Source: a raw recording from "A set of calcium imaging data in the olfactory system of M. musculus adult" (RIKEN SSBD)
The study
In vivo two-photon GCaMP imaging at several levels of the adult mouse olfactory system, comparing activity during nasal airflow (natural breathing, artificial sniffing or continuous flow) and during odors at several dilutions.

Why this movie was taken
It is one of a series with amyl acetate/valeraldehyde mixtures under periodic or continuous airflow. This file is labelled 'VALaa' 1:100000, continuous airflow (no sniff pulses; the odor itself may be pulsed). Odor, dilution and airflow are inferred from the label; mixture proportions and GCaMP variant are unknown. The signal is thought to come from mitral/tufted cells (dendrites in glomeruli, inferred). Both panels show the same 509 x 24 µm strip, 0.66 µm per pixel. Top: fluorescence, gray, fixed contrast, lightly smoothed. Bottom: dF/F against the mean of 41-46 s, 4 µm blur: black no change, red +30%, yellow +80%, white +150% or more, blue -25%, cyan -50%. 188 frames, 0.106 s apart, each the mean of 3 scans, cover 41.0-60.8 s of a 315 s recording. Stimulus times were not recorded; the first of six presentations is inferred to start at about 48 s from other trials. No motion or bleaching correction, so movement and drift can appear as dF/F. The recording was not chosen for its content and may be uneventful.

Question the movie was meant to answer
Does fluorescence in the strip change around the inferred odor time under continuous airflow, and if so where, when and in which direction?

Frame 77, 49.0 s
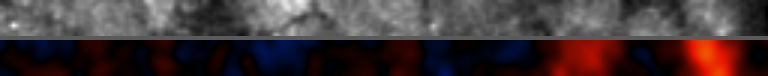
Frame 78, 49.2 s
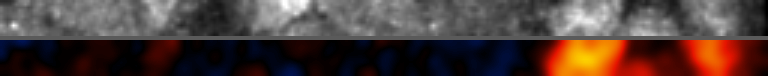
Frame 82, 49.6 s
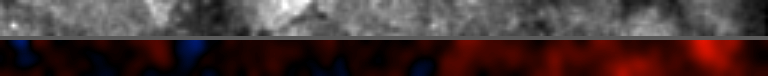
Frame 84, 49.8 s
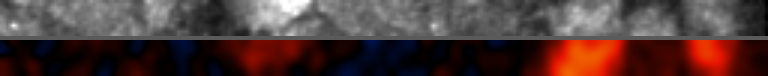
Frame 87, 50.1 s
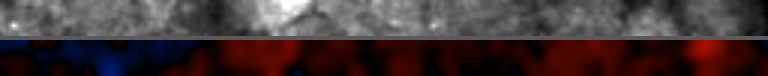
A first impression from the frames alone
Two mitral/tufted domains fire a synchronized pair of bursts about 0.6 s apart, with no third, under continuous airflow. Seen: both domains rise at 48.9-49.2 s. The inner one falls almost to baseline by 49.6-49.7 s. Both jump together at 49.8 s and have ended by 50.1-50.3 s. The notes report a similar pair at nearly the same times in the other continuous-airflow trial. Established: sniffing normally packages odor input, so temporal structure without sniff pulses needs another source. Inference: candidates are pulsed odor delivery, an intrinsic glomerular burst-and-refractory cycle limited to two cycles, or a breath locked to the odor. The steep, shared second onset suggests either common input or fast coupling between the domains.

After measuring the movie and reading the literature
Paired odor responses, cause untested, perhaps two puffs
Under a steady stream of air, two spots in a mouse's smell centre lit up twice about 0.6 s apart and then stopped; the odor arriving in two puffs is the likeliest cause, but no record of odor delivery exists to test it.

What cannot be tested comes first. No odor or breathing trace accompanies the recording and only the first of six presentations is in the file, so the cause of the pair is inferred.

What is seen: in the main movie both named groups of mitral/tufted dendrites brighten twice while air flows steadily. The inner domain goes +163%, +18%, +104%; the outer +104%, +34%, +83%. Neither rebound was matched by any quiet stretch of the same trace. The spacing is about 0.6 s and no third burst follows. The second onset is shared within a frame, but in the first the outer domain leads by about 0.1 s. Averaging three scans could blunt these peaks but not create the trough; movement and repeated frames do not explain it.

How far it holds: the inner domain repeats in 2 of 2 continuous movies, the outer in only 1 of 2, where 15% of null windows matched its rebound in the other. I withdraw my earlier claim that the dome and a distant domain share the pair in the main movie; they fail the same test. In the periodic movies neither named domain clearly shows two peaks (0 of 4, one borderline).

Best explanation: two puffs of odor timed to the artificial-sniff clock (about 60%, lowered after these checks). The inner interval, 0.62 and 0.63 s, is near the 0.599 s sniff period. Odor responses last about 1.0-1.3 s in all four movies, so two bursts may simply fit the odor length. The domain driven by airflow loses its rhythm under continuous flow (about 1% against 17-18%), leaving odor as a natural carrier.

Against it: the troughs in the inner domain are far deeper under continuous flow than periodic (5-11% of the first peak against 33-50%), the two event maps correlate only 0.38 in the second continuous movie, one of ten rhythm tests under continuous flow was slightly positive, and timing cannot separate 0.60 from 0.65 s. An ON-plus-OFF response to one pulse, an intrinsic cycle and breathing all remain possible.

The nearest opened paper shows mouse mitral/tufted cells following odor pulses at 2 Hz and faster (PMC9145232). Continuous airflow induced no slow rhythm in rats (PMC3027679), which counts against a self-made cycle. The likely source, Iwata and colleagues 2017, could not be opened; the record warns the odor may be pulsed. What would remain new is small: one more example of output cells apparently tracking odor supply, in one strip, without sniffing. The valve protocol would settle it.

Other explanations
1. ON plus OFF response to one odor pulse of about 0.6 s, or single uneven pulse: about 15%. For: exactly two events. Against: event maps correlate 0.84 in the main movie (but only 0.38 in AAval, which favours this rival). Not excluded.
2. Intrinsic burst-and-refractory cycle: about 10%. For: deep trough and later undershoot, pair clearer without sniff pulses. Against: interval near the apparatus clock; inner and outer show no excess 1.67 Hz rhythm outside the odor in 2 of 2 continuous movies.
3. Breathing or residual airflow gating one long pulse: about 10%. For: 1 of 10 domain-movie tests (bright domain, main movie) has 1.67 Hz amplitude above the neighbours' 95% level (2.1% against 1.8%), and the main movie's airflow domain peaks in one wide fit at 1.68 Hz with 1.5% amplitude. Against: that is near chance over 10 tests, and the airflow domain itself is within neighbours.
4. Motion or scanning artefact: under 2%; shift at most 0.3 px in the event, local, no repeated frames. (Remainder: unlisted.)

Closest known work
Nearest: PMC9145232 (opened in passages): mouse mitral/tufted cells follow odor pulses at 2 Hz and up to 20 Hz. Same: output cells tracking odor near this rate. Differs: freely breathing, electrophysiology, pulses known. If two puffs were given here, nothing new remains beyond a calcium example under steady airflow.
PMC3027679 (opened in passages): in rats continuous nasal airflow induced no slow LFP rhythm. Same: airflow uncoupled from breathing. Differs: rat, clean air for that test, no paired bursts.
PMC12506969 (opened in passages): secondary summary of Iwata et al. 2017.
PMC6597857 (passages): phasic M/T calcium responses to single odor inhalations; differs, pulsed inhalation.
PMC8059884 (passages): complex or biphasic glutamate input to M/T dendrites; differs, inhalation-linked.
PMC7378796 (passages): GCaMP6f sniff-locking. PMC3432043 (passages): not directly relevant.

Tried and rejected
Withdrawn after the null test: pairs in the dome and bright domains of the main movie; a clear pair in the AAval continuous outer domain; clear two-component responses in periodic movies.
Rejected: motion, saturation, repeated frames; full synchrony of both bursts; a third burst in the main movie. The AAval continuous outer domain has a +28% blip at 51.5 s, the size of isolated bumps elsewhere in that domain.
Residual 0.6 s rhythm under continuous airflow: 9 of 10 domain-movie tests within neighbouring frequencies, 1 slightly above (bright, main). The same measure finds the rhythm in periodic movies in 10 of 10 tests at or above the 95% level (inner of AAval Per only equal to it).
Literature: no two-cycle burst under constant flow found in the searches.

